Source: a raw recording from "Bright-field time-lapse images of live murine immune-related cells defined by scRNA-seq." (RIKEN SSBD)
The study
The depositors filmed single live mouse cells without labels, then isolated each with an automated cell picker and profiled it by single-cell RNA sequencing, which gave its type. One set covers three cell lines (T cell, leukemia, hematopoietic progenitor); the other covers primary blood CD4+ T, CD8+ T and B cells.

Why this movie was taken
It is one of many recordings pairing a cell's bright-field appearance over time with its sequencing-defined type; it was not chosen for any event. This cell was assigned to the T cell line; the three lines were apparently imaged as a mixture (inferred from the file name). Greyscale transmitted light, one focal plane, Nikon Ti2-E, 20x objective; brightness is optical contrast and depends on focus, not a reporter. 30 frames, 1 min apart, 0 to 29 min. The field is 32 x 32 µm, enlarged 4x from 100 x 100 pixels (0.08 µm per pixel as shown), so fine detail is limited. Contrast is fixed; no frames were dropped or averaged. The crop appears re-centred on the cell in each frame, so travel cannot be read. No treatment is recorded; medium, temperature and substrate are unknown.

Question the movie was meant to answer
What do the outline, size and internal texture of this cell look like over 29 min, and do they change?

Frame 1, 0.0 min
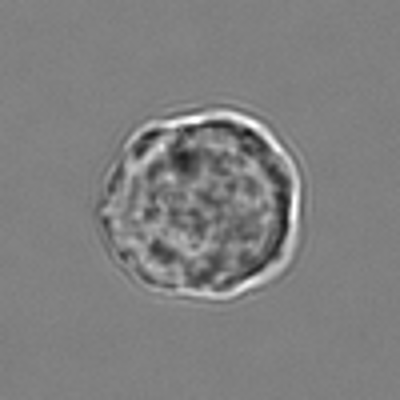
This is a single mouse T cell line cell, a continuously proliferating lymphocyte that sequencing later assigned to its type. Under its plasma membrane lies a thin actomyosin cortex, whose tension rounds the cell up and whose local remodelling makes ruffles, blebs or protrusions. In lymphoid lines a large nucleus usually fills most of the interior, leaving a narrow cytoplasm for mitochondria, vesicles and the centrosome. The recording asks how stable this architecture is over 29 minutes in a cell given no recorded stimulus, so that its appearance can be paired with its transcriptome.

At the start the cell is rounded and unpolarised, with no leading lamella or trailing uropod. It spans about 15 µm, roughly half the field and about twice the width of a typical resting blood lymphocyte, which fits a growing, cycling line cell. Its margin is continuous and gently scalloped, with one small point on one flank, so the cortex is probably under uneven tension or slightly ruffled. The interior is finely mottled by refractive differences, likely from chromatin and organelles together; a curved boundary inside one edge may be the nuclear envelope or a membrane fold, but no nucleus can be outlined securely. The intact edge and textured contents give no sign of lysis, or of the shrinkage and fragmentation of apoptosis.

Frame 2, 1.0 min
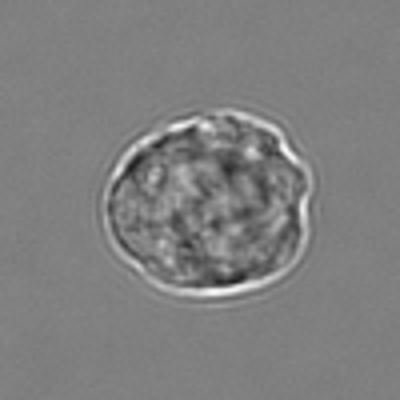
Within a minute the cell has remodelled its outline. It goes from roughly round to a slightly elongated oval about 16.5 by 15 µm, and the flank that carried the small point is now smooth. The opposite flank has gained a shallow notch beside a low bulge. Cortical actomyosin typically turns over in tens of seconds, so local contraction at the notch, with the neighbouring surface yielding to internal pressure, could deform the cell this fast. The bulge stays broad and contains mottled cytoplasm, unlike a clear, detached-membrane bleb, and no lamella or uropod has formed, so this is not yet polarisation.

The internal pattern has also been replaced almost entirely, and the curved boundary near one edge is no longer visible. Organelle movement may contribute, but a loosely attached cell rolling, or a small focus shift, could explain both this and part of the outline change. The margin remains continuous, so the membrane appears intact.

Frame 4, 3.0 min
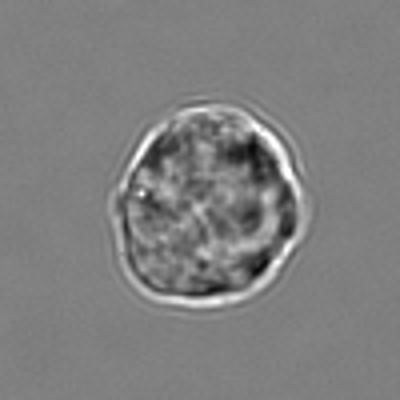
The cell keeps reshaping its surface without settling on a front or rear. The oval's notch and bulge give way at 2 min to several low lobes separated by a crease, and by 3 min these have smoothed into a blunt, rounded form about 16 by 15 µm. From 1 to 2 min the mottled interior keeps much of its pattern and orientation while the outline changes, so these lobes come from the surface itself deforming rather than from the cell rolling. Lobes that come and go within about a minute fit local cortical contraction and relaxation rather than sustained protrusion. By 3 min the pattern is largely replaced, so tilt or refocusing may have helped to smooth the profile. Faint, thin shoulders now project beyond the main edge on two opposite flanks, possibly shallow ruffles or bulges lying above or below focus. With diameters almost unchanged, there is no sign of swelling or shrinkage.

Inside, a small refractile body near one flank, perhaps a vesicle or lipid droplet, may be the one visible at 1 and 2 min, now closer to the membrane. Contrast is stronger in patches under the cortex, and a pale arc curves around part of the interior, possibly perinuclear cytoplasm; a focus change could produce both.

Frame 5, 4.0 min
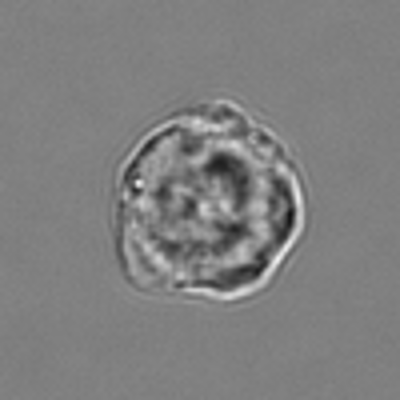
The cell is pushing out its surface at several sites at once, still without choosing a front. A smooth, pale, faint-edged lobe about 4 µm across now occupies one lower corner, set off from the mottled interior by oblique bands. A low cap and smaller bumps have risen along the opposite side. The pale lobe, with few visible organelles, resembles a bleb or a shallow lamella: probably cytosol filling where the cortex weakened, or local actin-driven spreading. The overall span, about 15 by 16 µm, has barely changed, so this is redistribution rather than swelling.

The refractile body stays beside the same flank, which makes a large roll less likely over this minute, though tilt or focus shift could still contribute.

The pale arc now extends into a partial ring around a mottled core roughly 9 µm wide. This modestly supports perinuclear cytoplasm surrounding a nucleus, but the boundary is incomplete.

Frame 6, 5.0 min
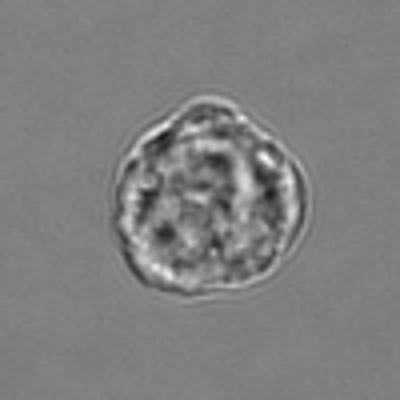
The cell is moving its surface activity from one site to another, still without a lasting front. The pale lobe at the lower corner has collapsed within a minute to a strip about 1 µm deep, which fits a bleb retracting as actomyosin reassembles beneath its membrane, or a brief lamella withdrawing. The retraction is incomplete: a beaded pale line, in nearly the same place as the bands at the base of the 4 min lobe, still runs inside the margin and may mark the old cortex or a fold. The low cap on the opposite side has meanwhile become a smooth dome about 4.5 µm wide, with textured contents, so the cortex there is probably yielding to pressure or being pushed by actin. A thin shoulder also rims one flank. The span remains about 15 by 16 µm, so volume shows no obvious change.

The refractile body is no longer visible at its flank, and a brighter, elongated one lies near the opposite side. It could be a different vesicle or droplet entering focus, so I would not call it transport. The pale arc persists on the same side of the core, arguing against a full roll and modestly supporting a perinuclear boundary, but altered rim contrast suggests some tilt or focus change.

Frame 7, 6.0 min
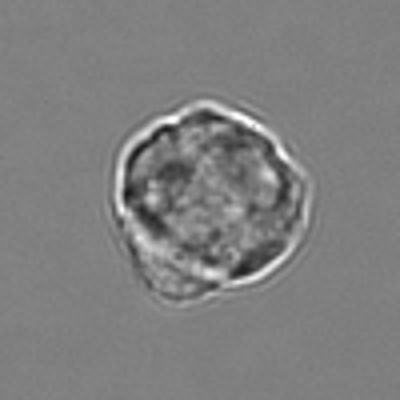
The cell has pushed out a broad lobe at the lower corner again while the dome on the opposite side has subsided to a low peak, so surface activity is still moving around rather than settling on a front. The lobe is about 9 µm wide at its base and 3 µm deep. A bright band that continues the line of the main cell edge divides it from the body, and its contents are finely grained. This fits a broad bleb, filled with cytosol where membrane lifted from a weakened cortex, or a shallow actin-driven lamella. A fold lying above or below the body is also possible. A pale line has bordered this corner since 4 min, with the lobe outside it shrinking to a strip at 5 min and refilling now, which suggests one persistently weak or active patch of cortex. A thin, faint-edged shoulder also still projects from the upper flank across the cell.

The span stays near 15.5 by 16 µm, giving no sign of swelling. The pale arc and elongated refractile body are no longer distinct, but the stronger rim and softer interior point to a focus change, so their loss says little about the nucleus or organelles.

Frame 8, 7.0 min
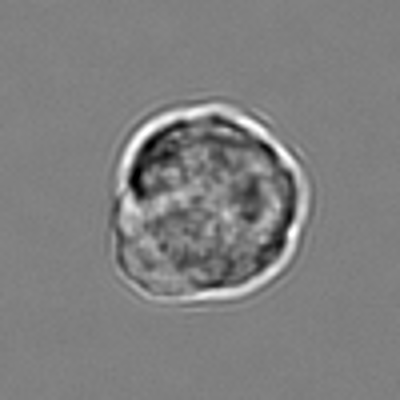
The cell has taken the new lobe into its main body instead of pulling it back in. The bright band that separated the two at 6 min is gone, and mottled cytoplasm now runs without a break into a broad, rounded lower corner. If the lobe was a bleb, the old cortex at its base has probably been dismantled, letting organelles and cytosol fill it while a new cortex forms under the outer membrane. A fold tilting into line with the body, or a focus change, could also erase the band.

A short pale step with dense contrast beside it remains on the flank where the lobe's upper edge meets the body, so the junction has not fully smoothed. The peak on the opposite side has flattened further, leaving a pale lens under the membrane, perhaps a thin strip of clear cytoplasm or a fold. The cell is now about 15.5 µm in both directions, rounder and still unpolarised, with no clear sign of volume change. The interior pattern has changed too much to follow individual organelles.

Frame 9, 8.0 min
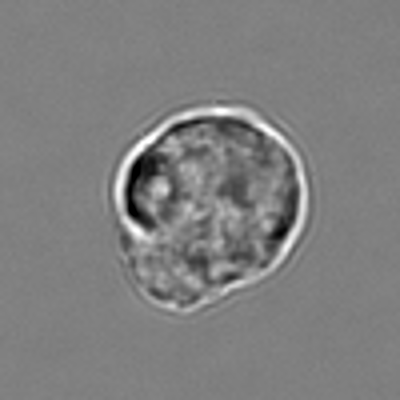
The cell has pinched its lower lobe off from the rounded body again, without closing the passage between them. On one flank the short step seen at 7 min has become a cleft, where the body's margin turns inward. The opposite side of the lobe now has a shallow concavity. Local actomyosin contraction at the base, with pressure holding the lobe out, could make such a neck; tilt of an overlapping fold remains possible. Mottled material continues through the neck, so the lobe holds organelles as well as cytosol and is no longer a clear bleb.

The 7 min merger therefore was not lasting incorporation. The repeated activity at this corner since 4 min strengthens the case for a persistently weak or active patch. The cell is also becoming longer through the lobe than across it, about 17 by 14.5 µm. That could be the start of polarity, though neither end is a defined front or uropod, and the projected area gives no clear sign of swelling.

A round refractile body about 1.5 µm across near the cleft flank is probably a vesicle or droplet newly in focus.

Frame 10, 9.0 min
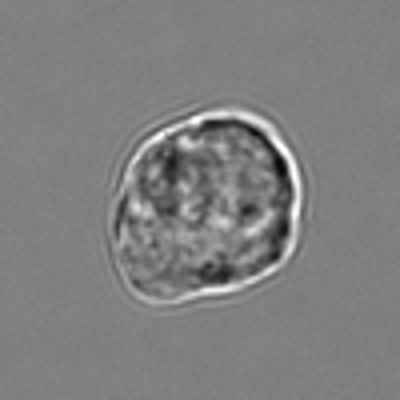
The cell has relaxed the neck at its lower lobe, so lobe and body again share a continuous, blunt outline. The cleft has opened out within a minute, and the opposite side keeps only a slight concavity. Loss of local actomyosin contraction at the base would let pressure push the neck outward and cytoplasm spread through it. Having merged at 7 min, pinched at 8 and merged again now, the corner itself behaves like a fluctuating patch of cortex. The whole cell, however, has become a more pronounced oval, about 17 by 14 µm, stretched along the axis through that corner. A weak, early polarity therefore stays possible, although neither end shows a lamella or uropod.

Near the former cleft, a thin crescent about 4 µm long lies along the flank, outside an inner pale line. It may be membrane lifted from the cortex, or the remnant of the fold seen edge-on. Dense contrast under the margin has shifted from this flank to the opposite one, so tilt or refocusing probably contributes to the smoothing.

The round refractile body is no longer distinct. The projected area gives no clear sign of volume change.

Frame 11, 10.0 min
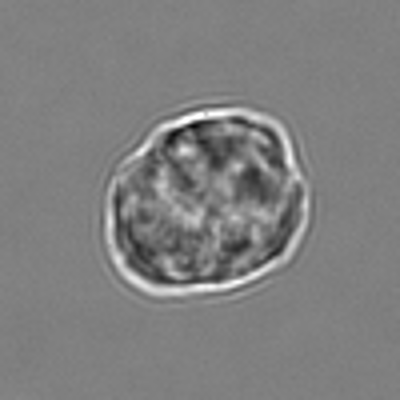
The cell has redistributed its surface activity to both flanks while the lower lobe has been drawn into a broad, rounded base. The flank that carried the thin crescent at 9 min now bulges outward with mottled cytoplasm reaching its margin, and a shallow concavity marks its upper end. If that crescent was lifted membrane, cytoplasm has probably filled behind it.

On the opposite flank the cell has raised a low shoulder about 7 µm long and 1.5 µm deep. It begins at a small notch, where a pale line continues the upper body's edge inward beneath it. A shallow bleb over a remnant of old cortex would look like this, as would an overlapping fold or ruffle.

The cell as a whole is still an oblique oval, about 17 by 14 µm, along nearly the same axis as at 8 and 9 min, without clear volume change. Loss of the lower lobe argues against a uropod forming there, but the elongation has outlasted it, so the body is not simply relaxing back to a sphere. The altered interior still allows tilt, rolling or refocusing.

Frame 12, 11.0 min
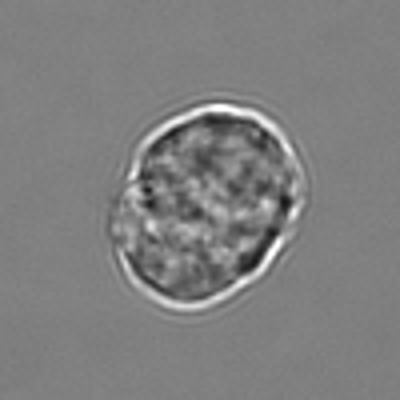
The cell has stretched into its most elongated form so far, a smooth oval about 17 by 13.5 µm, and confined its protrusive activity to shallow patches on both flanks. The oval lies along roughly the same axis as over the last three minutes. Higher cortical tension around the waist could hold this shape, as could the tilt of a slightly flattened cell. The flank that bulged with mottled cytoplasm at 10 min now carries a pale, faint-edged lobe about 6 µm long and under 2 µm deep, while the concavity above it has filled out into a smooth curve. Dense spots along its base roughly continue the body's margin, perhaps remnants of cortex or organelles held behind it. A thin bleb or ruffle, refracting less light than the body, would look like this; so would a bulge above or below focus. The weak rim alone is not evidence of rupture, since grainy contents remain and nothing visibly spills out.

On the opposite flank the shoulder has subsided into a faint, narrow strip, probably as cortical tension recovered. Projected area shows no clear change. Both ends of the oval are smooth, without a lamella or uropod, so this is elongation without a defined front, and the reworked interior allows some rolling.

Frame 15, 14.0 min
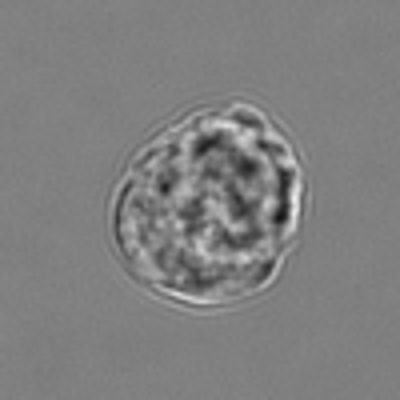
The cell keeps breaking its surface into short-lived protrusions, now scattered around much of its margin, as its elongated form relaxes. At 12 min a thin-rimmed lobe 5 to 6 µm long and 2 µm deep rises where the faint strip had been. Its clear contents and the dense line across its base make this the most bleb-like protrusion so far: membrane probably lifted from cortex, and cytosol filled the gap faster than organelles could enter. Also at 12 min the lower corner that was active up to 9 min again carries a mottled lobe, about 2.5 µm deep behind a pale band some 7 µm long. By 13 min the bleb-bearing flank is smooth, consistent with retraction, while the opposite flank has become rough and beaded. By 14 min the rough flank has smoothed in turn, and a small cap nearly 3 µm wide has appeared at the top beside a thin shelf.

Pale curves partly enclose a mottled core at 12 min and again, off-centre, at 14 min. They could border an eccentric nucleus, but at 12 min part of the curve is the base of the lower lobe, so this is weak support. The oval shortens to about 16 by 14 µm by 14 min; without sustained shrinkage or separated fragments, this blebbing alone does not indicate apoptosis.

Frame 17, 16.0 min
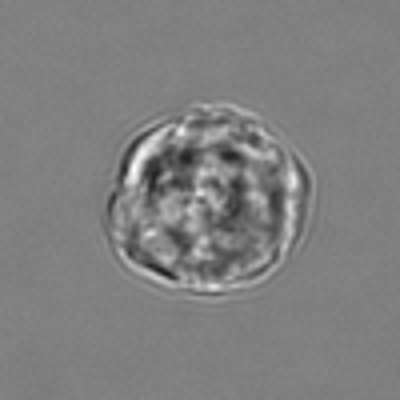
The cell first turns as a unit, then goes from one small protrusion to several at once. Between 14 and 15 min its interior mottling keeps its pattern but rotates by about 20°, so the whole cell, or at least its contents together, has turned. At 15 min most of the surface is taut and slightly angular, the cap seen at 14 min has flattened, and a clear cap about 3 µm long stands alone on one flank, too far round to be the old cap carried by the turn. By 16 min that flank carries a thin crescent roughly 8 µm long and 1.5 µm deep, divided from the body by a bright line. A similar crescent lines the opposite upper flank, and a wrinkled cap has risen between them.

The first crescent may have grown from the small cap as membrane peeled sideways off the cortex, or be a new one: blebs in Arp3-depleted T cells expand in about 19 s and retract in about 32 s [PMC7028084], so one could vanish between frames. Overlapping ruffles or folds would look similar. The wrinkled cap may be membrane buckling as cortex contracts beneath it, though this is a guess. Surface activity remains spread out, giving no stable front.

A bright refractile body at 15 min is no longer distinct at 16, so refocusing or rolling probably contributes there. The span, about 16.5 by 14.5 µm, gives no sign of swelling or shrinkage.

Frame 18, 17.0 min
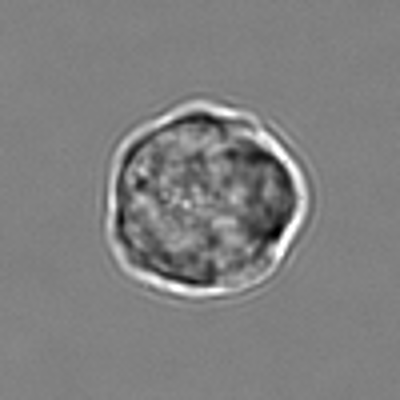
The cell has drawn most of its surface back onto the body. The crescents on both flanks and the wrinkled cap are gone, leaving a mostly smooth, blunt-cornered outline. If the crescents were blebs, actin and myosin probably reassembled under the lifted membrane and pulled it in, as blebs in other cells do within a minute or two. The stronger, nearly continuous rim and softer interior also indicate a focus change, which could hide thin folds, so the retraction may be less complete than it looks.

Two patches remain active. A short shelf overlaps the upper flank, probably a remnant of the cap or crescent. A pale, fine-grained lobe about 6 µm long bulges slightly at a lower corner, with dense contrast at both ends of its base and a weaker rim. Cortex there may be yielding to pressure, or a fold may lie out of focus.

The span, about 16 by 15.5 µm, is essentially unchanged, and there is still no front or uropod.

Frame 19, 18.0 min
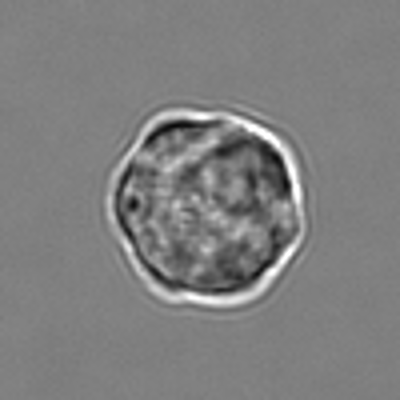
The cell has turned as a whole by about 20° and marked off a broad lobe at the upper flank, still without committing to a front. Its mottled interior keeps its pattern through the turn, and a dense body about 1 µm across near the margin travels nearly 2 µm along one flank in the same rotational direction, so this is rotation of the cell rather than organelle transport. The pale lobe of the lower margin has given way to a smooth edge with continuous dense contrast, while a pale, weak-rimmed patch now lies on the neighbouring flank. The turn would carry the lobe toward that flank, so it has probably moved round and flattened rather than simply being drawn in.

At the upper end, a pale band about 7 µm long runs obliquely inward from a slight dip in the margin, enclosing a mottled lobe about 7 µm wide. The 17 min shelf, also carried by the turn, may have grown into this as its fold lengthened. Pressure-driven bulging beside contracted cortex, or overlapping membrane, would fit, and since the contents are textured this is not a clear bleb.

The span stays near 16 µm, with no clear volume change.

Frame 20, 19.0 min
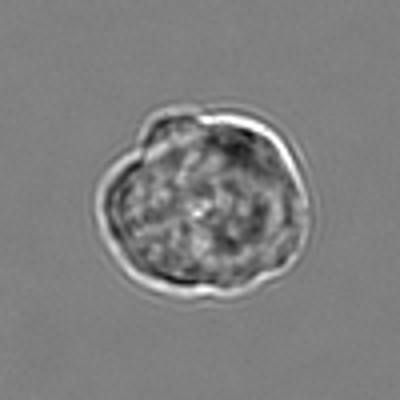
The cell has set its upper lobe apart from the body by reshaping the surface around it. The flank below has bulged outward, turning the slight dip seen at 18 min into a sharp notch. The lobe now stands as a distinct cap about 5 µm wide and 2.5 µm deep, narrower than before. The pale band across its base lines up with the body's margin on both sides, as expected if membrane had lifted off a persisting cortex, or if a fold were overlapping the body edge-on. Faint grain inside means that some organelles may have entered, so a purely cytosolic bleb is less likely.

The opposite lower margin, smooth a minute ago, has broken into shallow scallops with a weaker rim, probably as cortical tension became uneven again.

The cell is now about 17 by 15 µm; widening with a matching loss of height suggests deformation rather than swelling. The dense flank body is no longer distinct, so rolling or refocusing probably contributes, and there is still no defined front.

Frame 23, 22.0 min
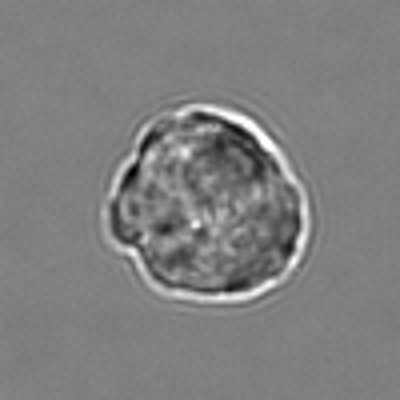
The cell has taken back one set of protrusions, raised another, and shifted activity to a different flank. At 20 min the upper cap merges into the body as a blunt taper, its basal band gone. By 21 min a pale band marks it off again, and the cell also carries a clear bleb-like bump about 2 µm wide on the upper far flank and a mottled lobe at a lower corner, bounded by another pale band and a notch. By 22 min all three have subsided, probably as contractile cortex re-formed beneath them, while the flank beside the old cap bulges in two low lobes, the larger ending in a sharp notch.

A dense arc along one side of the core from 20 to 22 min could be the nuclear edge or the body's margin beneath overlapping lobes. A central refractile body, probably the same vesicle or droplet, stays in view, arguing against a large roll but not a modest tilt. At about 16 by 15.5 µm, the cell shows no clear volume change or stable front.

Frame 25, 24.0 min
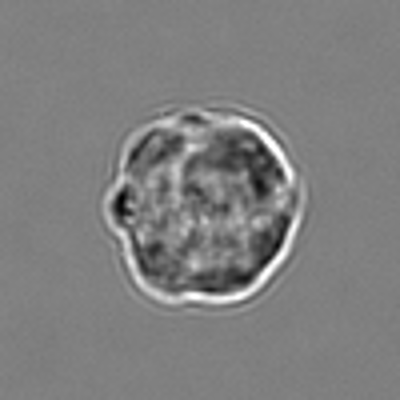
The cell first pulls its surface taut, then releases small protrusions at several separate sites. By 23 min it has absorbed both flank lobes and the sharp notch into a smooth, blunt-cornered outline, probably as cortical contraction spread tension around the body. By 24 min that flank carries a smaller bump, about 4 µm long and 1.5 µm deep, with dense contents. A cap about 3 µm wide has risen at the top over a pale line.

On the opposite flank, a gap in the rim at 23 min becomes a thin, faint-edged crescent. Membrane peeling off a locally weakened cortex would fit this sequence. From 23 to 24 min the interior mottling keeps much of its pattern and orientation, so the bump, cap and crescent are changes of the surface itself and not old folds rolled into view.

A pale band beside the rounded core persists from 23 to 24 min, modestly supporting perinuclear cytoplasm next to an eccentric nucleus. The central refractile body, distinct at 23 min, is no longer so at 24; since the rest of the interior has hardly turned, it has probably drifted slightly out of focus. The span stays near 15.5 to 16 µm, with no clear volume change or stable front.

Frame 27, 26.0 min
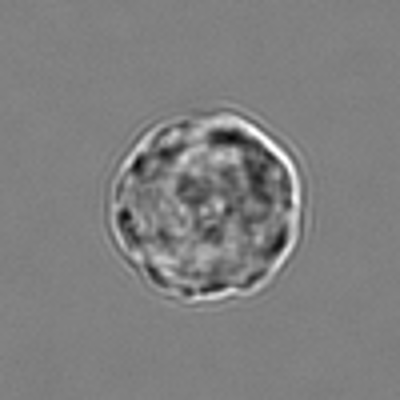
The cell has reeled in its protrusions over two minutes and rounded up under a more even surface tension. The flank bump spreads into a low swelling about 5 µm long at 25 min and is flush with the body by 26 min. This stepwise flattening fits cortex re-forming under the membrane and drawing it in. The top cap and opposite crescent are already gone at 25 min, when an oblique pale band and a notch briefly set off an upper lobe. That boundary has largely smoothed by 26 min.

New activity is small: the lower margin breaks into shallow scallops, with dense patches beneath, probably where cortical tension is uneven.

At 25 min the oblique band runs on into the pale band that borders the core, so that border could be the base of the lobe, or a fold, as readily as perinuclear cytoplasm; at 26 min a pale arc lies over the core.

The cell is now nearly circular and just under 15 µm across. Its projected area has fallen by about a tenth since 25 min, several times what the flattened swelling can account for, with the margin drawn in almost all round. The weaker rim suggests that a focus change contributes; rounding up out of the focal plane or a real loss of volume cannot be told apart in one plane.

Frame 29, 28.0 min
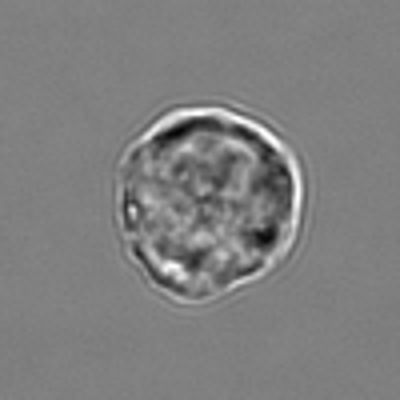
The cell lets one corner bulge, then largely draws it back, continuing the cycle of local yielding and recovery. By 27 min a pale, thin-rimmed lobe about 8 µm long and 2 to 3 µm deep has replaced the scallops at one lower corner. It is sparsely textured, suggesting mostly cytosol behind membrane lifted from a weakened cortex. By 28 min that corner is a blunt taper with dense contrast under its edge and mottled contents, as expected if cortex re-formed and organelles moved in; a fold tilting out of view could look similar. A small shelf on the opposite lower flank also subsides, leaving a shallower concavity.

A refractile body, probably a vesicle or droplet, stays beside the same flank from 27 to 28 min, arguing against a large roll. Yet the pale arc is clearest on opposite sides of the core in these frames, so it is weak evidence for a fixed nuclear boundary.

The cell measures about 15.5 by 14 to 14.5 µm, and its projected area stays at the smaller value reached at 26 min even though the rim is strong again. Loss of rim contrast alone therefore does not explain the smaller outline, but there is no progressive shrinkage, and no front has formed.

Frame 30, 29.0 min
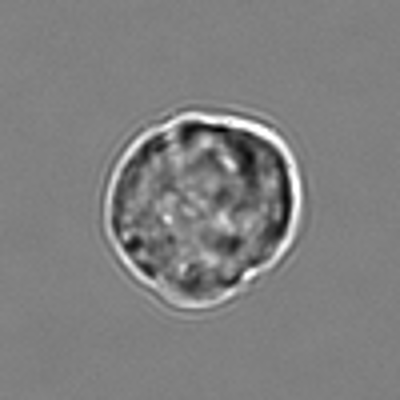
In its last recorded minute the cell fills out one flank and keeps a shallow protrusion at its base, still without a front. The flank that held the refractile body has swung outward into a smooth, even curve with a stronger rim, as expected if cortical tension there has evened out, although a focus change would also strengthen the rim. At the lower end, a pale cap about 7 µm wide and 1 to 1.5 µm deep sits between a notch and a slight inflection, with dense patches along its base. Membrane lifting from a weakened cortex, or an overlapping fold, would fit.

The flank's refractile body no longer stands out, the pale arc is lost, and a bright rod about 1.5 µm long appears beside the core, so tilt or refocusing probably contributes.

The span, about 15.5 µm each way, ends close to where it began, and the projected area has regained much or all of what it lost at 26 min. A recovery within one minute argues that the smaller outline was rounding or focus rather than lasting shrinkage. Over 29 minutes the outline and internal texture therefore fluctuated continually around a size that varied by about a tenth, with no visible division, lysis, fragmentation or lasting polarity.

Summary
This T cell line cell holds a rounded shape through a membrane backed by what is probably a contractile actomyosin cortex. Where that cortex weakens, internal pressure can push membrane out; where it re-forms, the surface is drawn back. The movie shows the shape changes, but not actin, myosin or pressure.

The cell began rounded and unpolarised, and reshaped its margin within a minute. A lower corner bulged at 4 min, shrank to a strip at 5 and refilled as a broad lobe at 6, which merged at 7, pinched at 8 and relaxed by 9. From 8 to 12 min the cell was an oval along one oblique axis, most elongated at 11 min (about 17 by 13.5 µm), while activity moved to both flanks (10 to 11 min). A clear, bleb-like lobe stood out at 12 and crescents at 16 that were mostly gone by 17. An upper cap stood out at 19 min, merged at 20 and reappeared at 21. The surface smoothed at 23 and 26 min, bulged at one corner at 27, and ended nearly round with a shallow cap at 29. The cell turned by about 20° at 14 to 15 and 17 to 18 min; rolling or refocusing probably contributed at other times.

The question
The movie answers the question clearly for outline, partly for size and only in places for internal texture. The outline changed continually: it was rounded at 0 min, lobed at 6, oval and pale-edged on one flank at 11, capped and scalloped at 19, and nearly round again at 29. Mean diameter stayed near 15 to 15.5 µm. Projected area was largest at 19 to 22 min, fell by about a tenth between 25 and 26, stayed low to 28 and recovered at 29, so there was no sustained trend, although one focal plane cannot give volume. The interior was always mottled. Its pattern held still from 1 to 2 and 23 to 24 min, when the outline nevertheless changed, so real surface deformation occurred without rolling. It turned as a unit in the two rotations above. Between many other frames it was largely replaced, and there organelle movement, rolling and focus changes cannot be separated. The nucleus was never outlined securely. No division, lysis, fragmentation or lasting polarity was seen.

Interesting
1. Lobes often appeared and withdrew within one to three minutes without cell loss, which could mean non-apoptotic blebbing driven by weak adhesion, temperature or light stress. Another cell of this line and a progenitor cell in the same dataset also raised and lost lobes, so the behaviour is not special to this cell. Blebs in Arp3-depleted T cells expand in about 19 s and retract in about 32 s [PMC7028084], so some may have come and gone between frames. I am moderately confident of blebbing, but not of its cause. Faster imaging with membrane and F-actin reporters, an annexin V check, myosin inhibition and varied light dose would test this.

2. Lobes recurred at a lower corner (4 to 9 and 12 min, perhaps 27) and an upper flank (18 to 21 and 25 min), some with a pale band at the base. These could be persistently weak cortical patches with old cortex left beneath, or overlapping folds. Confidence is low because the cell turns, so the same place in view need not be the same membrane. Three-dimensional imaging of cortical actin, with a fiducial mark on the surface, would distinguish them.

3. A pale arc intermittently bordered a mottled core (4, 14, 23 to 26 min), possibly perinuclear cytoplasm around an eccentric nucleus. Confidence is low, since at 12 and 25 min it ran into the base of a lobe, and its side changed between 27 and 28 min. A live DNA dye with z-stacks would locate the nucleus.

4. The oval shape at 8 to 12 min lasted longer than any single lobe yet formed no lamella or uropod. It could be abortive polarity, or a slightly flattened cell seen in tilt. Confidence is low; a uropod marker and z-stacks would decide.

